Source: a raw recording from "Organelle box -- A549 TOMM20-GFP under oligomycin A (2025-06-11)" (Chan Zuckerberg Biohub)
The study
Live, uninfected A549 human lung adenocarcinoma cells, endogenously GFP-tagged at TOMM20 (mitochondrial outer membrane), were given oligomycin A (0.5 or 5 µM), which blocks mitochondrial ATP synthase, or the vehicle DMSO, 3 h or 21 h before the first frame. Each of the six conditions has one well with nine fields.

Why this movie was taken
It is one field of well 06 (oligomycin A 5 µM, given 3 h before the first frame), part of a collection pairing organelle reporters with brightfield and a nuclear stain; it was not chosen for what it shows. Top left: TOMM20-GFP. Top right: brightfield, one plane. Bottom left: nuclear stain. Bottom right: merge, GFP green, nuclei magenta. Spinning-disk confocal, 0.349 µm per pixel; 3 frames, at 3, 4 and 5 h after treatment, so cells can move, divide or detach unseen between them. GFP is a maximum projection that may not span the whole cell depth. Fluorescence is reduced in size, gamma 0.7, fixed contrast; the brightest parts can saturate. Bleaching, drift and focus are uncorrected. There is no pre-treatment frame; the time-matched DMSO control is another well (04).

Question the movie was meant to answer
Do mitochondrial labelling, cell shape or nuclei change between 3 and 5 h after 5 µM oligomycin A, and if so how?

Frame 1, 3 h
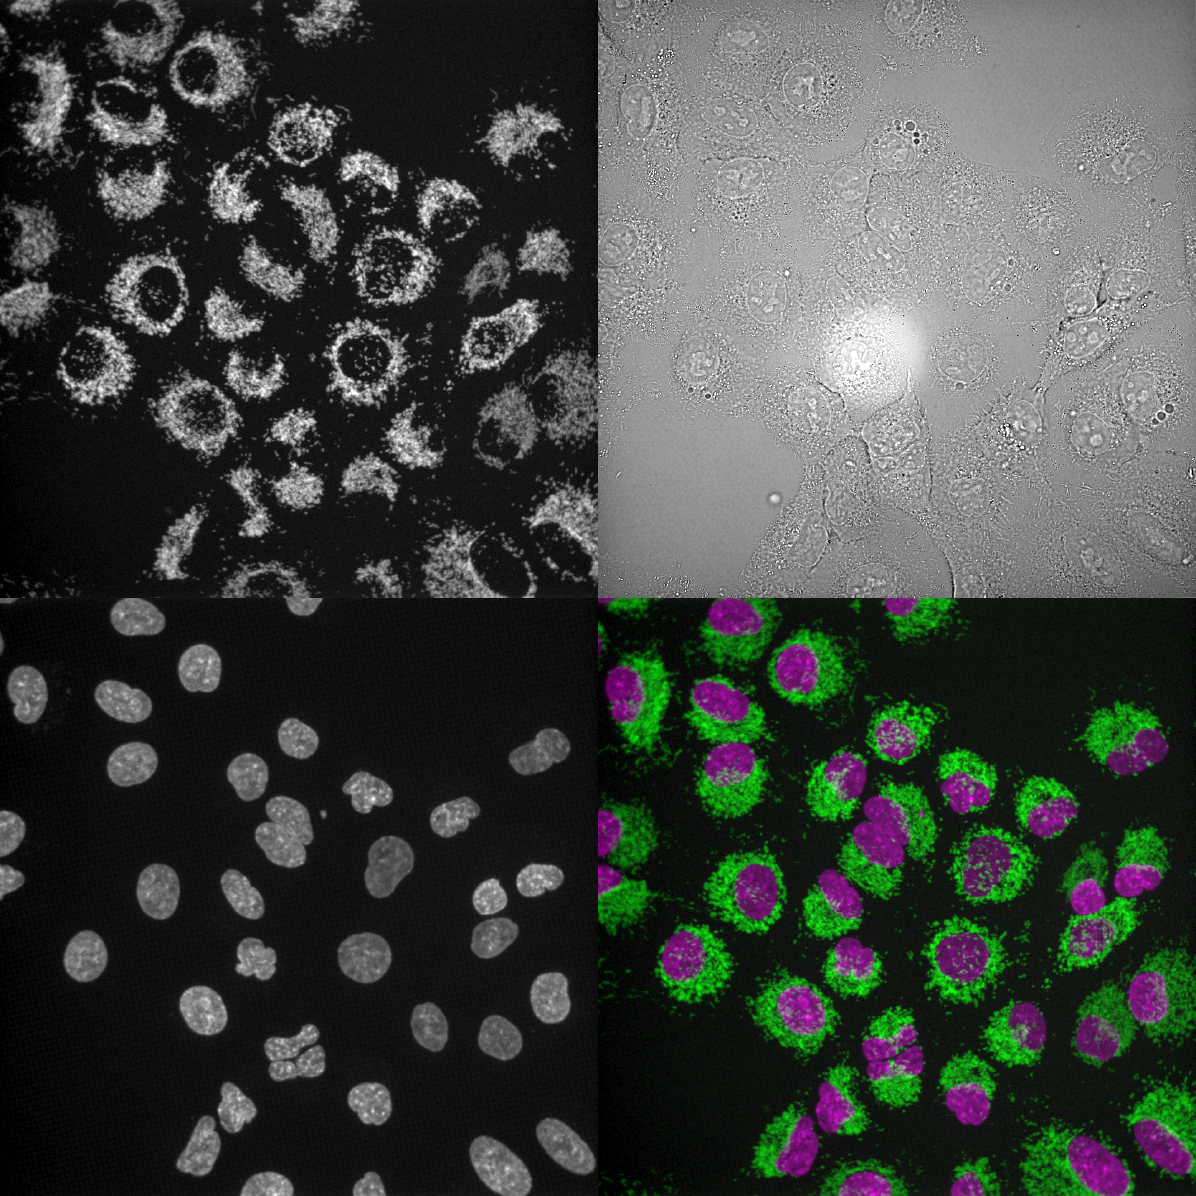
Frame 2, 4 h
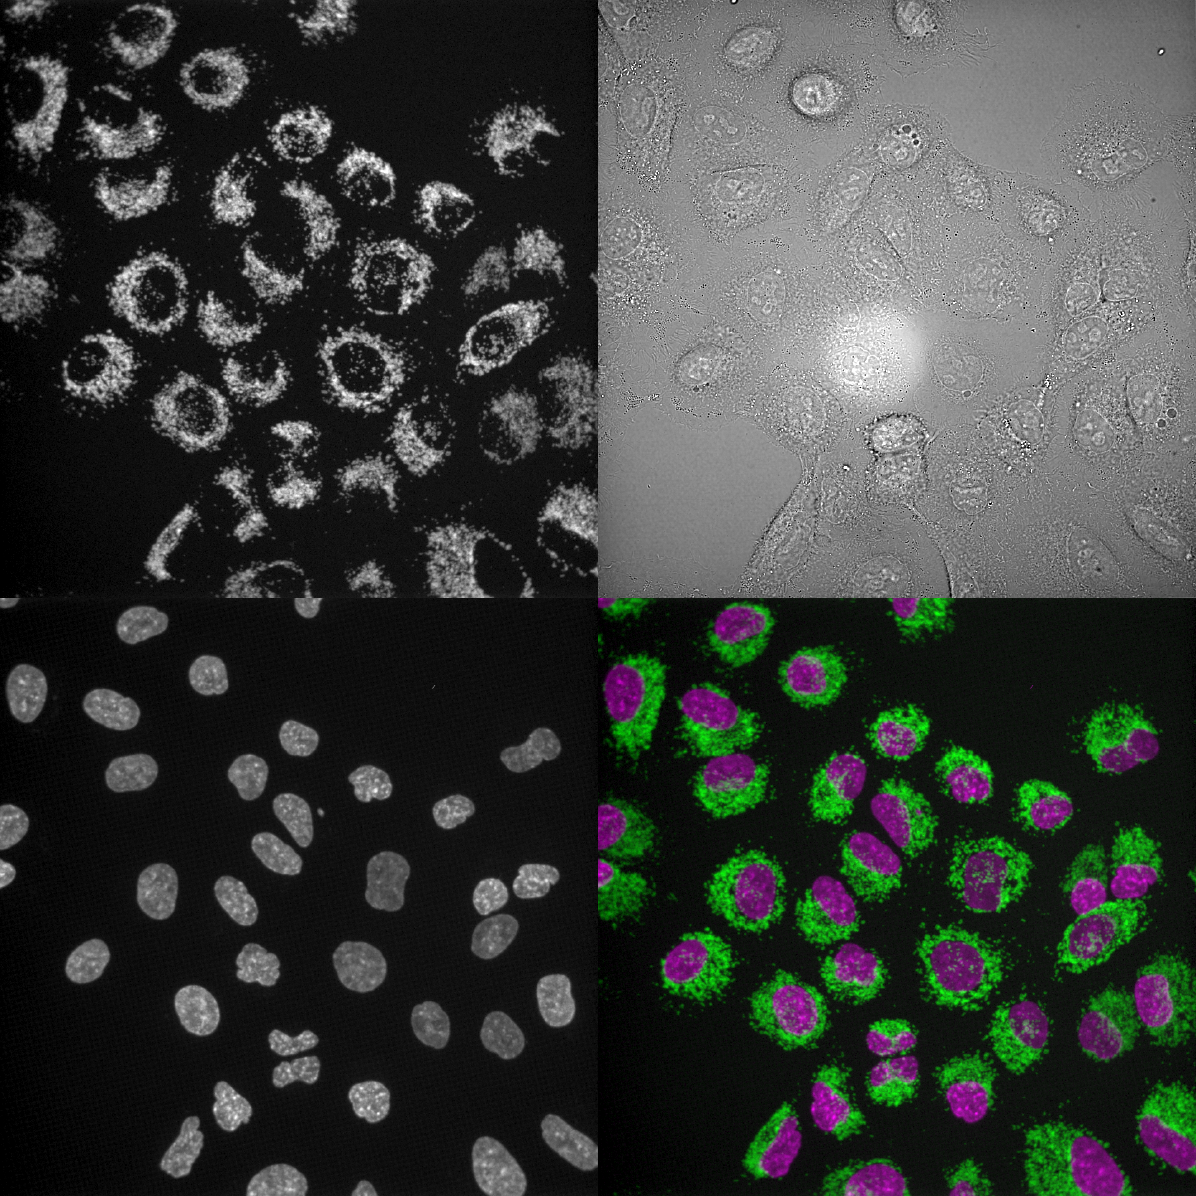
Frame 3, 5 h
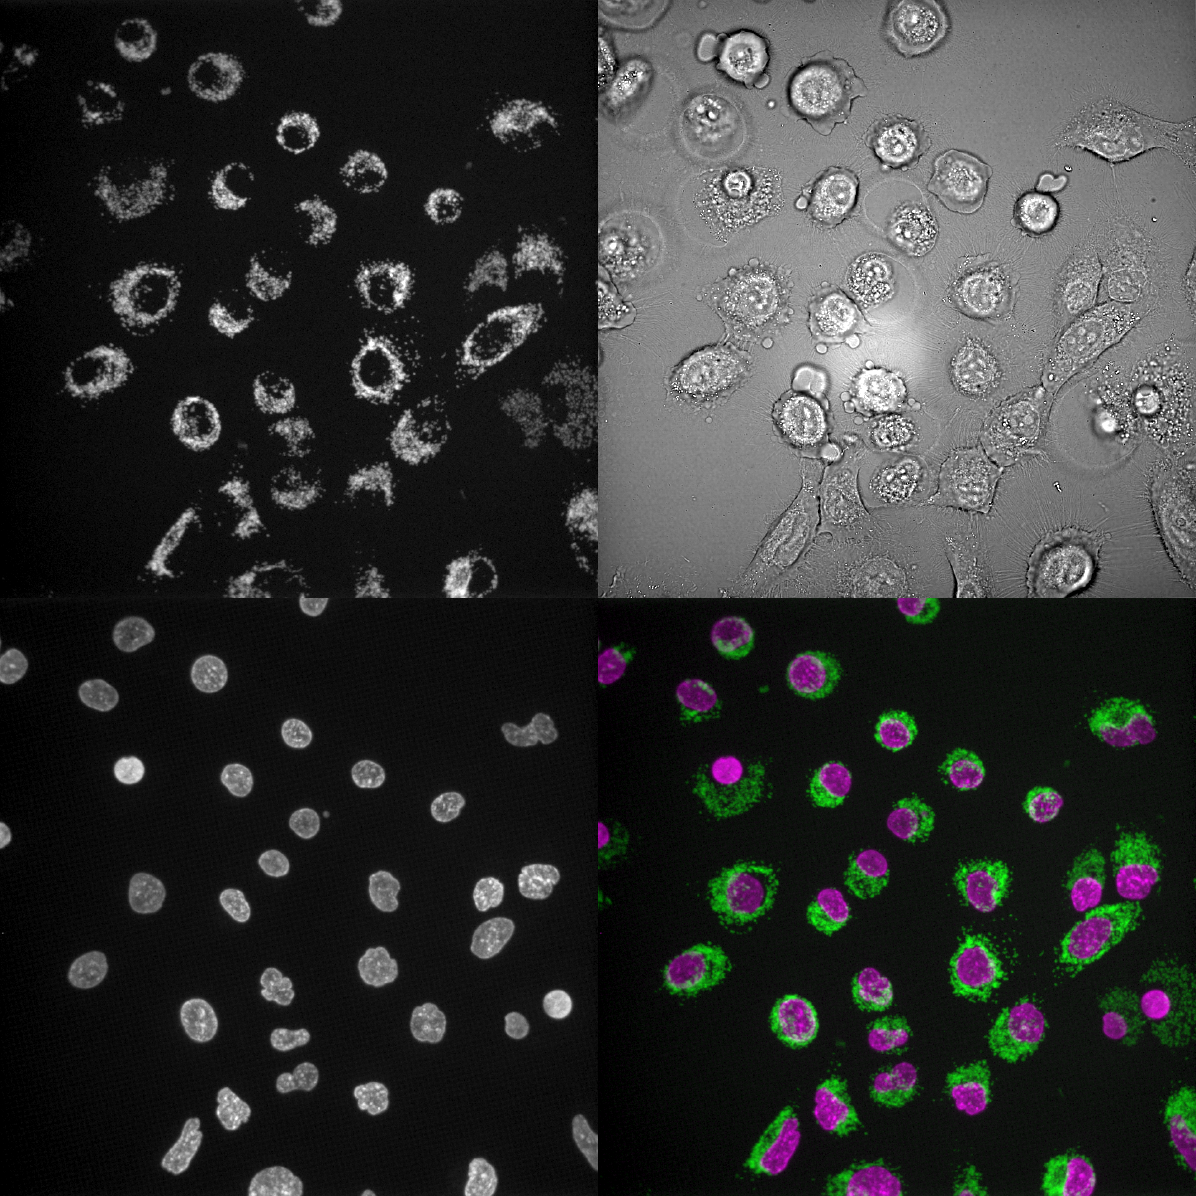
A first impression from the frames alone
Large, thin membrane balloons arise within one hour after 5 µM oligomycin, in some cells as a near-concentric envelope and in others as a one-sided balloon. Seen: at 5 h thin, low-contrast membrane outlines much wider than the cell body surround or flank at least eight cells; none is visible at 4 h. Some encircle a granular core almost evenly, others project from one side, and the TOMM20 signal stays in the core. Comparison from the earlier notes: one DMSO field rounds up too but has no such balloons, and a 21 h field shows some rounding without them. Known: ATP depletion can weaken cortex-membrane attachment and cause swelling. Inference: recent ATP synthase block plus a stress shared by all wells may exceed what ion pumps and cortex can sustain. An even envelope would mean the membrane detaches all around rather than at one weak point.

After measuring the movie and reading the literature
Stressed cells balloon in one high-dose drug well
Five hours after a high dose of a drug that blocks mitochondrial ATP production, thin clear membrane balloons surrounded or flanked nine cells in one field and more in a second field of the same well, but none was seen in four fields from other wells; with one well per treatment, the drug is not proven to be the cause.

The cause cannot be tested here: there is one well per condition and no ATP, membrane or dye-exclusion reporter. What can be said is descriptive.

The balloons are real. At 4 h the A549 cells are mostly flat. At 5 h many have retracted, and nine in this field carry a thin, smooth, pale outline 20-31 µm across. Seven of nine stand clear of the 4 h baseline in the fit; two rest on the eye. Mitochondrial GFP stays in the core in five of seven sampled; the other two were uninformative. Two look near-concentric and six mainly one-sided, so membrane lifting off all round is possible in a minority and not shown. Brightfield is a single plane, so projection did not create the outlines.

Retraction is not an oligomycin effect. In the DMSO well median nuclear area drops from 1430 to 937 pixels, against 1504 to 975 here, and the 0.5 µM field behaves alike. Light, dye, temperature and medium are candidate shared stresses that cannot be told apart. Yet the DMSO and 0.5 µM fields show only small blebs, fibres and rounding, while the second well-06 field balloons even more. Two 21 h fields show none at their last frame. In shuffled tiles the centre cell ballooned in 5 of 20 from well 06 and 0 of 40 from four fields of other wells; counting any balloon in view, 11 of 20 and 0 of 40. I had seen the fields, tiles overlap, and fields share a well.

The favoured account is that cells recently deprived of mitochondrial ATP cannot hold volume and cortex together under a second stress. Oncotic blebbing after ATP depletion is established (PMC3513597), so the kind of event is known; only this pairing is left as new.

Several results go against it. Small dense blebs are also commoner in well 06 (8/20 tiles against 2/40), so this well may simply be more stressed. Its nuclear stain was about twice that of wells 04 and 05 at 3 h, so the wells differed beforehand. Nuclei shrink, unlike the oncosis in a check. In HEK293T cells oligomycin slightly raised cytosolic ATP. The automatic detector gave no support because it failed. A well-specific accident therefore remains a serious rival.

The record has no paper and reports no such result. Replicate wells, wells unimaged until 5 h, and dye-exclusion and ATP reporters at minute-scale frames would decide. Equal ballooning in replicate DMSO wells, or none in replicate 5 µM wells, would refute the drug's role.

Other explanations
1. Well-specific accident (edge, imaging order, evaporation, medium, dye amount): about 25%. For: one well, sudden onset after two normal frames, different nuclear-stain level at 3 h, more small blebs too. Against: nuclear shrinkage (34-36%) is the same in wells 04, 05 and 06. 
2. Imaging or dye phototoxicity without a drug effect: about 10%. For: DMSO cells retract too; blebbing is a recognised phototoxic sign (PMC11567556); well 06 starts with brighter nuclear stain, perhaps more dye. Against: by 5 h the DMSO and 0.5 µM nuclei are brighter (0.499, 0.494 vs 0.343, 0.378) without balloons. 
3. Oligomycin alone, no second stress: about 7%. Against: none in one 5 µM field at 21 h, and onset coincides with shared retraction. Adaptation and milder stress at 21 h (nuclear area 1341 to 1121 px) cannot be separated. 
4. Nuclear bubbling death after UV (PMC4480731): about 2%. Against: that is one bubble per cell, coming from the nucleus; in the second well-06 field some cells have several, and here nuclei lie apart from one-sided balloons. 
5. Optical halo or retraction fibres: about 1%. Against: smooth, curved thin outlines with clear interiors, absent around equally rounded cells in wells 04 and 05.

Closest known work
Nearest opened: PMC3513597 (in part), review; ATP depletion weakens membrane-cytoskeleton attachment and gives oncotic swelling and blebs (astrocytes in 1 mM azide, 5 and 25 min). Same: energy block, translucent swelling, blebs. Differs: other cells and inhibitor, no shared second stress, no dose or time contrast. 
PMC11322923 (opened in part): Acetalax causes oncosis with swelling, blebbing and ATP loss in breast cancer lines via TRPM4. Differs: other drug and cells; nuclei swell, here they shrink. 
PMC10000496 (opened in part): oligomycin 100 µM in HEK293T lowers mitochondrial ATP about 10% and raises cytosolic ATP about 10%. Same drug; no ballooning in the passages read. 
PMC11567556 (opened in part): phototoxicity in organoids; blebbing named as a sign. No oligomycin. 
PMC4480731 (opened in part): UV/cold nuclear bubbling; other origin and form. 
PMC3720895 (not opened, abstract): nanosecond pulses, water uptake, swelling and rupture; other trigger. 
Left as new: only the pairing of oligomycin with a shared stress in A549 cells and the balloon form at 5 h, in one well; not found in my searches.

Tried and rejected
Automatic circle detector (a first version, a check, gave no output): fires on empty background and misses visible balloons, so its counts are not used; it gave no support for a well-06 excess (the 0.5 µM field had the most hits). Arc fit: high 4 h floor (3.2-4.8), fails to separate G and H, not run on controls; used for size only. GFP sampling failed in B and C. Displayed GFP loss is not a drug effect, as DMSO falls equally. Nuclear stain rises strongly in wells 04 and 05 (0.144 to 0.499; 0.171 to 0.494) but little in well 06 (0.312 to 0.343; 0.293 to 0.378); unexplained, and it shows that wells differed from the start. All-round detachment was not demonstrated.

